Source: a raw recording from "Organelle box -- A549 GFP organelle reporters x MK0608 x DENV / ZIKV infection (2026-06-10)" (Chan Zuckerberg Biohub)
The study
Live A549 human lung adenocarcinoma cells carry one GFP organelle marker and one mCherry virus reporter. Wells combine the antiviral MK-0608, which blocks viral genome replication, or its solvent DMSO with no infection or the virus matching the reporter (dengue for pAL40, Zika for pAL17).

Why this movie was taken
It is one field of many, from well 09: uninfected, with 30 µM MK-0608, a control for the drug without virus. Nobody chose it for what it shows. Top left: GFP-TOMM20, mitochondrial outer membrane. Top right: label-free phase, one plane. Bottom left: mCherry pAL40, a dengue infection sensor; from general knowledge, such sensors are anchored in the endoplasmic reticulum and move into the nucleus once cut by viral protease. Bottom right: merge, GFP green, mCherry magenta. Spinning-disk confocal, 0.352 µm per pixel; four frames, at 0, 6, 12 and 18 h after the first. Cells can move, divide or detach unseen between frames. GFP is a maximum projection that may miss part of the cells' depth. Fluorescence is shown at gamma 0.7 with fixed contrast; the brightest parts can saturate. Bleaching, drift and focus are uncorrected. Fields of one well may overlap and are not independent replicates.

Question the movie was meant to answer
In uninfected cells given the drug, do mitochondria, the sensor's distribution or the cells themselves change over 18 h, and if so how?

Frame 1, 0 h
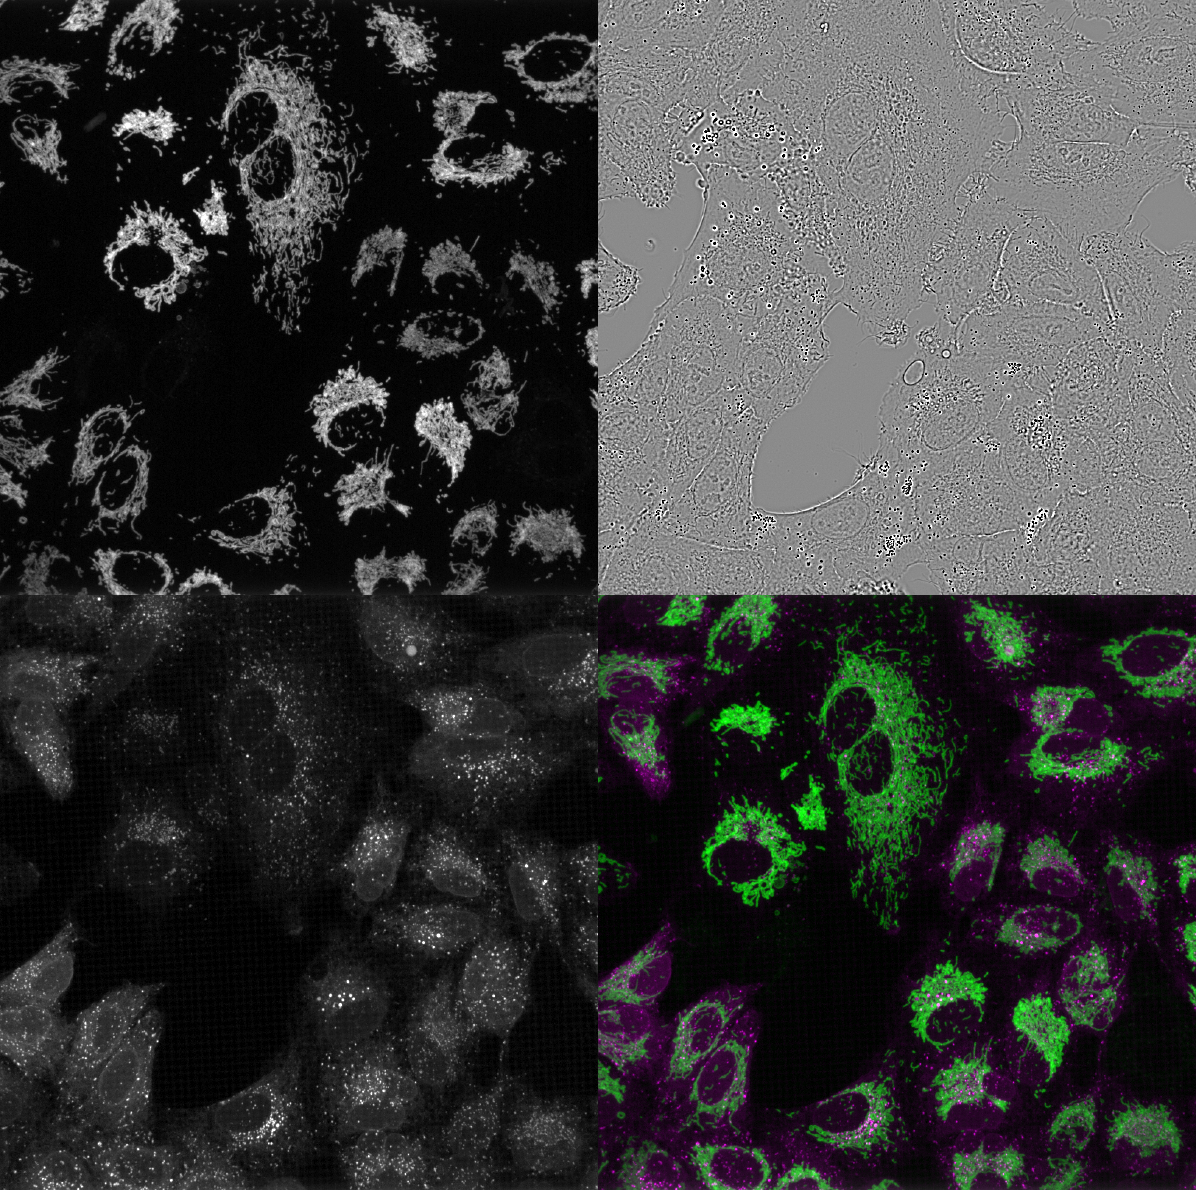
These A549 cells form a patchy epithelial sheet in which GFP-TOMM20 marks the mitochondrial outer membrane and pAL40 waits for dengue protease. MK-0608 is a nucleoside analogue aimed at the viral RNA polymerase. Related 2'-C-methyl nucleotides can be built in, inefficiently, by the mitochondrial RNA polymerase and then stop it (PMC3499576), so mitochondria are a sensible place to look for off-target harm. Without virus, the sensor should stay uncut.

At this first time point the mitochondria look healthy in form: most cells hold branched, thread-like networks packed around or capping the nucleus, with no general breakup into fragments. Some bright cells already have shorter, knobbly ones. One very large cell, apparently with two nuclei, has a dense network around them that gives way, in its tail and along one side, to many separate short threads a few micrometres long. Phase also shows cells where neither reporter is evident, so expression varies and dark areas are not all empty.

pAL40 gives a diffuse signal, with faint rims around nuclei as expected of a sensor held in the endoplasmic reticulum, plus bright puncta often clustered beside the nucleus, probably endosomes or lysosomes where acid-resistant mCherry collects. Several nuclei already carry sensor signal as strong as their cytoplasm; with no virus present, that is background against which any later change must be judged. Phase-dense granules crowd some cells, possibly lipid droplets or other vesicles. The time since drug addition is not given, so this may not be a pre-drug state.

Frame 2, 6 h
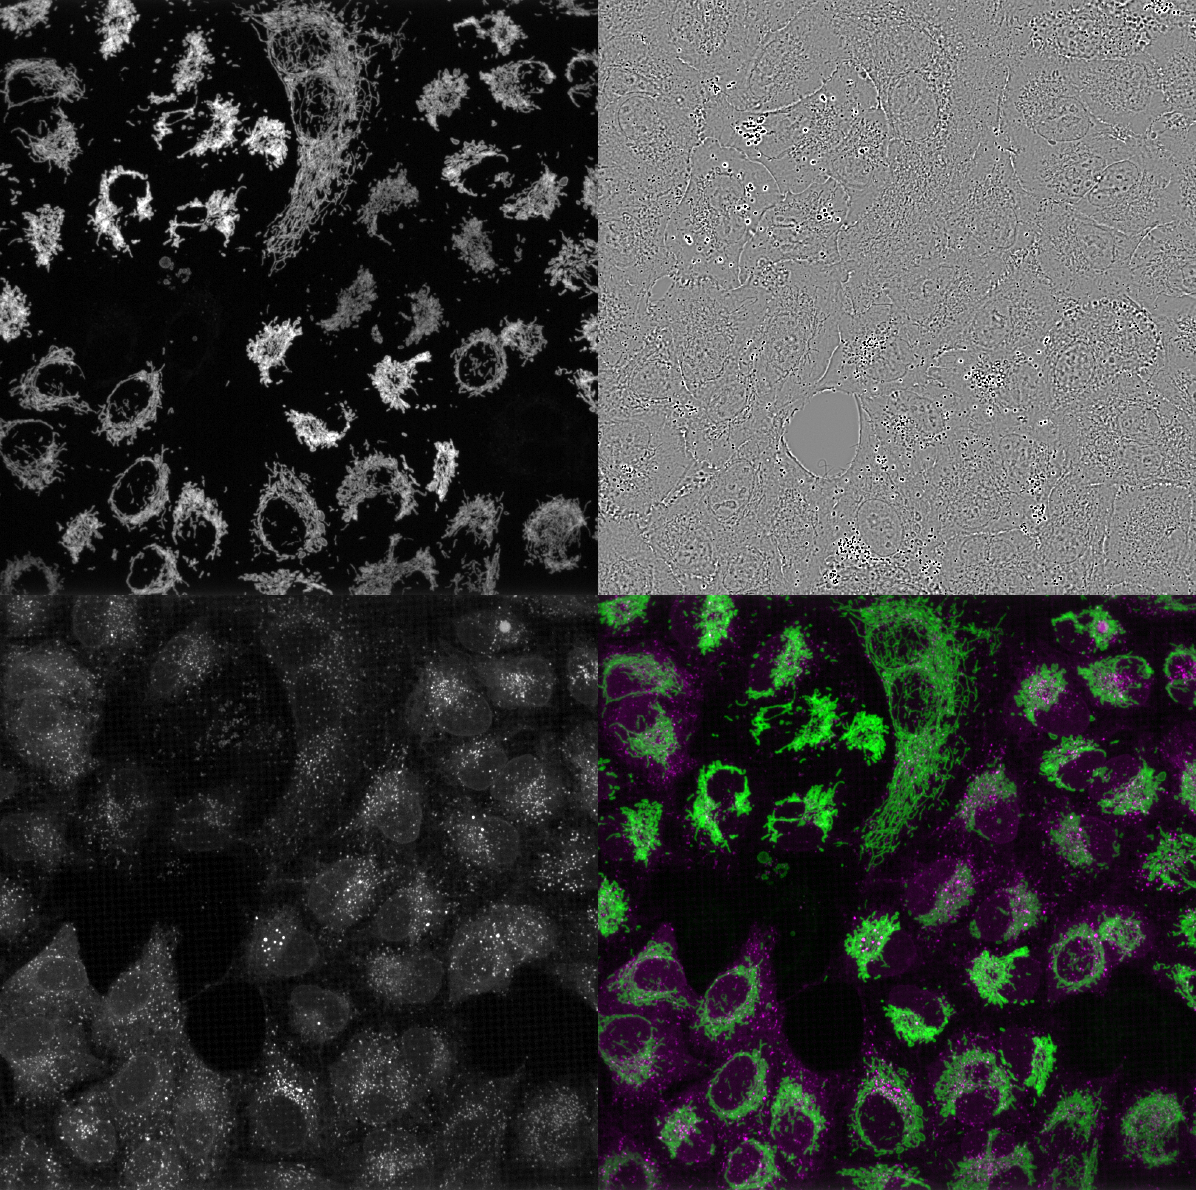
The sheet is closing its gaps. Phase shows that the long central opening has shrunk from about 1,900 to 500 µm², a small, smooth-edged oval; the gap at one side is covered and the one opposite is down to a slit under 10 µm long. Cells have moved in different directions, which stage drift alone cannot explain: one with large pAL40 puncta has shifted toward the remaining hole. Crawling and spreading probably do most of this. More cells with bright TOMM20 now sit beside the giant cell; they could have arrived or come from unseen divisions.

The giant cell has become narrower, and the scattered short threads that filled its tail have been replaced by long, roughly parallel, cross-linked filaments. The mitochondria there have probably fused or grown into one another along microtubules as the cell elongates, or the network has moved into the tail. Either way this is the reverse of fragmentation. Elsewhere the networks stay threadlike, though compact in some cells, so nothing suggests general drug injury.

pAL40 keeps its diffuse signal and perinuclear puncta, with no sheet-wide move into nuclei, as expected without viral protease. Without the DMSO wells, none of these changes can be assigned to MK-0608.

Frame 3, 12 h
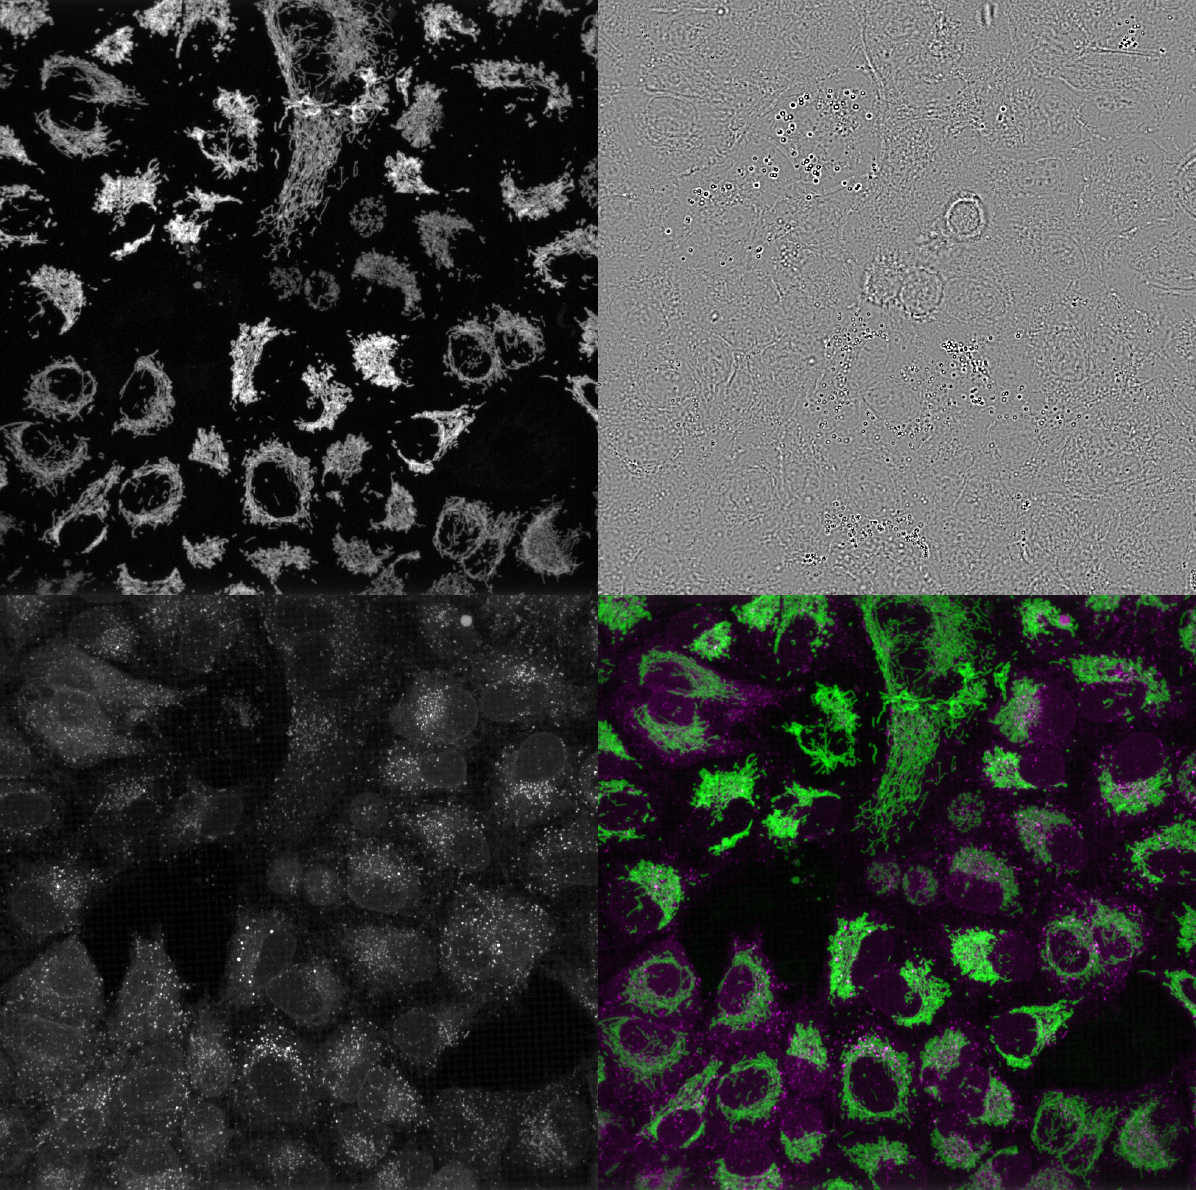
The sheet has finished closing: in phase, cells now cover the oval hole, and pAL40-positive cells sit where it was. The sensor's remaining dark areas still contain cells in phase, so they mark weak or absent expression.

The new event is rounding. Three small, compact cells about 13 to 15 µm across, one alone and two touching, have appeared near the tip of the giant cell's tail, with dim TOMM20 broken into short pieces. They probably come from the group of four dim-TOMM20 cells that were spread there at 6 h. That group now numbers five, three rounded and two flat, so one cell has been gained, which fits the touching pair being daughters finishing division; mitochondria normally fragment in mitosis (PMC8595210). The lone cell may be entering it. However, the bumpy outline of one of the pair and the small bodies nearby also fit blebbing, dying cells; whether they re-spread would help decide.

Clumped, brighter mitochondria now cross the giant cell's middle, probably from a neighbour crawling over or under it, since its own long filaments persist. Elsewhere networks remain threadlike, and pAL40 shows no sheet-wide nuclear shift. Any injury is local, and a drug effect is unproven.

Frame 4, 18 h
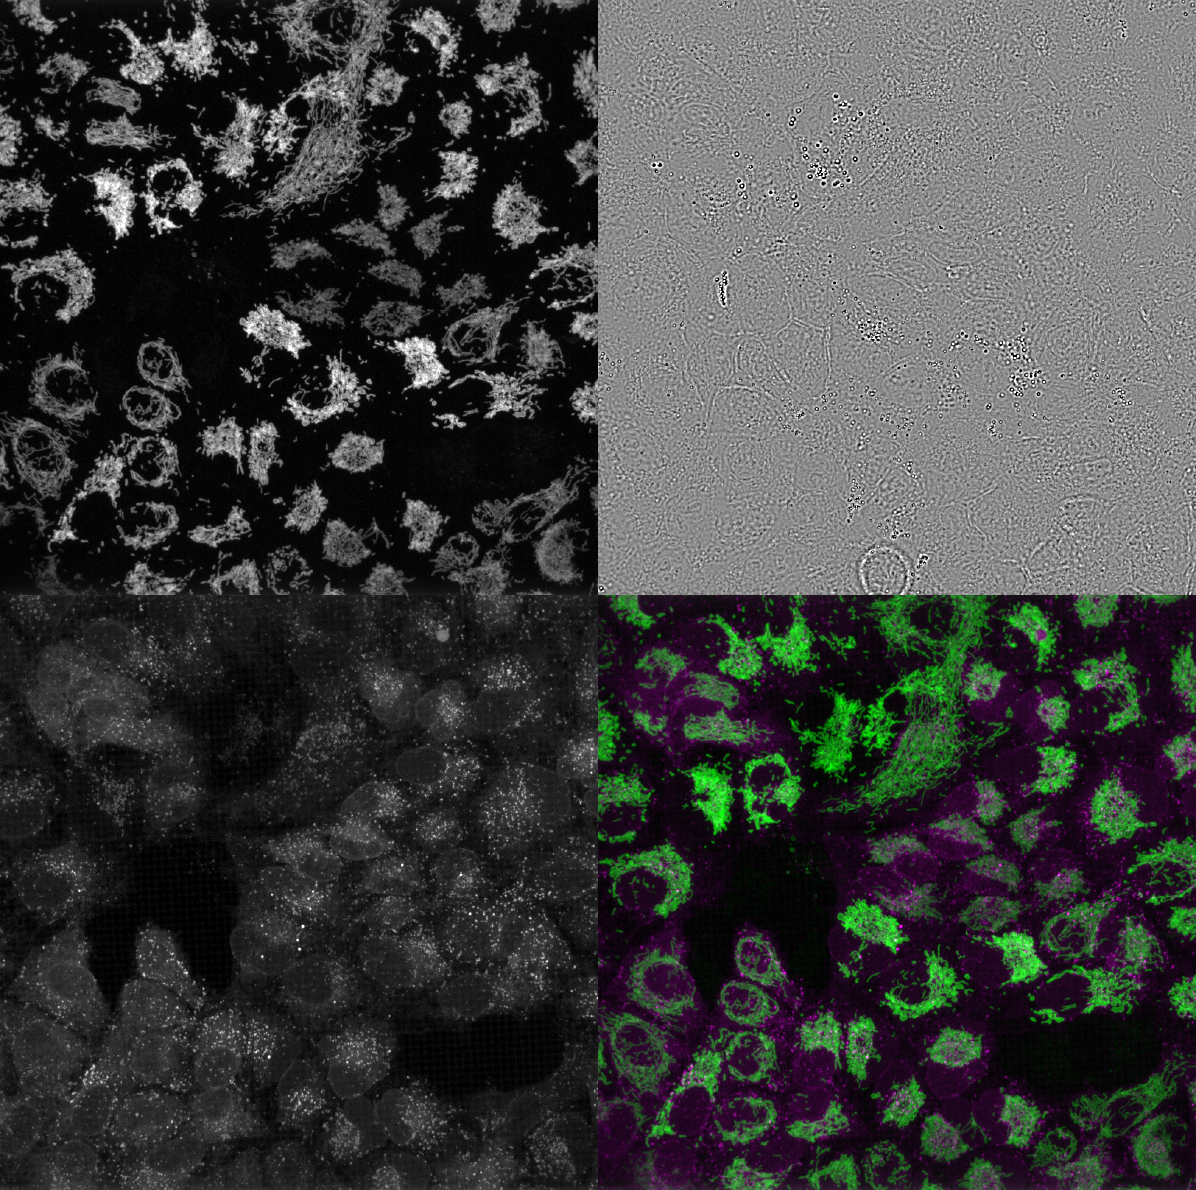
The cells are still dividing after 18 h in this field. The three rounded cells have gone, and eight flat cells with the same dim TOMM20 now fill their area, where there were five including the rounded ones. Their mitochondria are spread out again and phase, though softer than at first, shows little debris, so the rounding was most likely mitosis and the 12 h suggestion of dying cells is weakened. Arrival from elsewhere remains possible. A newly rounded cell at the lower edge, with mitochondria scattered as short pieces, is probably entering division. Two more places look like completed divisions: two neighbouring cells with the same bright perinuclear pAL40 puncta lie where one large ring-shaped network was, and two small stacked cells have replaced the single pointed pAL40-bright cell bordering the reporter-dark area.

The giant cell's tail has swung round and fanned out, its long filaments intact. Some bright cells hold shorter, knobbly mitochondria, as some did at 0 h, and threadlike networks persist, so there is no clear sheet-wide fragmentation. pAL40 stays diffuse and punctate without a general nuclear shift. MK-0608 has evidently not stopped growth here, though a milder effect needs the DMSO wells.

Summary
These A549 cells form an epithelial sheet that closes gaps by crawling and spreading and adds cells by division. Without dengue protease, pAL40 should stay uncut. At 0 h the sheet is open in several places, and GFP-TOMM20 shows mostly threadlike mitochondrial networks around or beside nuclei. By 6 h the central gap has shrunk from about 1,900 to 500 µm², and by 12 h cells cover it. A group of dim-TOMM20 cells numbers four at 6 h, five at 12 h, when three are round with mitochondria in short pieces, and eight flat cells at 18 h, so mitosis is the likeliest reading. Two other single cells are replaced by pairs by 18 h, and another is rounded at the lower edge. More, smaller cells fill the field, through division, arrival or both. A giant, apparently binucleate cell changes shape from 0 to 6 h, as short separate mitochondria in its tail give way to long, connected filaments that then fan out by 18 h. Throughout, pAL40 stays diffuse and punctate.

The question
Partly answered. The cells change clearly: the sheet closes (0 to 12 h), becomes more crowded, and probably keeps dividing (12 and 18 h). Mitochondria change locally, with short pieces in rounded cells and longer, connected filaments in the giant cell. Knobbly, compact networks occur in some bright cells from 0 h and in DMSO too, so they are not a sign of the drug. All four frames keep threadlike networks without sheet-wide fragmentation. pAL40 shows no general move into nuclei, although some nuclei carry signal from 0 h; in a dengue-infected DMSO field most nuclei fill brightly by 12 h, so a real shift would have shown. Two uninfected DMSO fields also keep threadlike networks, unshifted sensor and rounding cells, and the one that starts with a gap has closed it by 6 h. So 30 µM MK-0608 causes no obvious collapse here. A rough count of mitochondrial clusters rises from about 46 to 65 here and 49 to 57 in one DMSO field, which gives no hint of arrest but is not a growth rate. Modest slowing, altered respiration or subtle mitochondrial effects cannot be judged from so few fields without a pre-drug frame.

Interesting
1. Neighbouring dim-TOMM20 cells round up in the same frame (12 h), and the dim group doubles from four to eight between 6 and 18 h. They may be one clone with inherited expression and related cell-cycle timing. Moderately likely for inheritance, weak for timing. Imaging every 10 minutes with lineage tracking and a DNA dye would test both.

2. The giant cell's tail goes from short, separate mitochondria to a connected, aligned network in 6 h and keeps it to 18 h, although the nuclear end is cut off by the field edge later. Fusion or growth along microtubules may do this, or movement of the network into the tail. It may be a polyploid cell formed by failed cytokinesis or cell fusion. The change is clear; its cause and the cell's origin are guesses. Photoactivated matrix GFP would show mitochondrial fusion; DNA content, tubulin staining and brief nocodazole would help, as would the frequency of such cells in DMSO.

3. Some nuclei show pAL40 signal as strong as their cytoplasm without virus. Some sensor may be misplaced or cleaved by host proteases, or out-of-focus signal may overlap the nucleus. The signal is fairly clear, the cause uncertain, and it stays well below the filled nuclei of infected cells. Confocal z-stacks, a protease-resistant sensor and blotting would separate these, and would set the false-positive rate for infection.

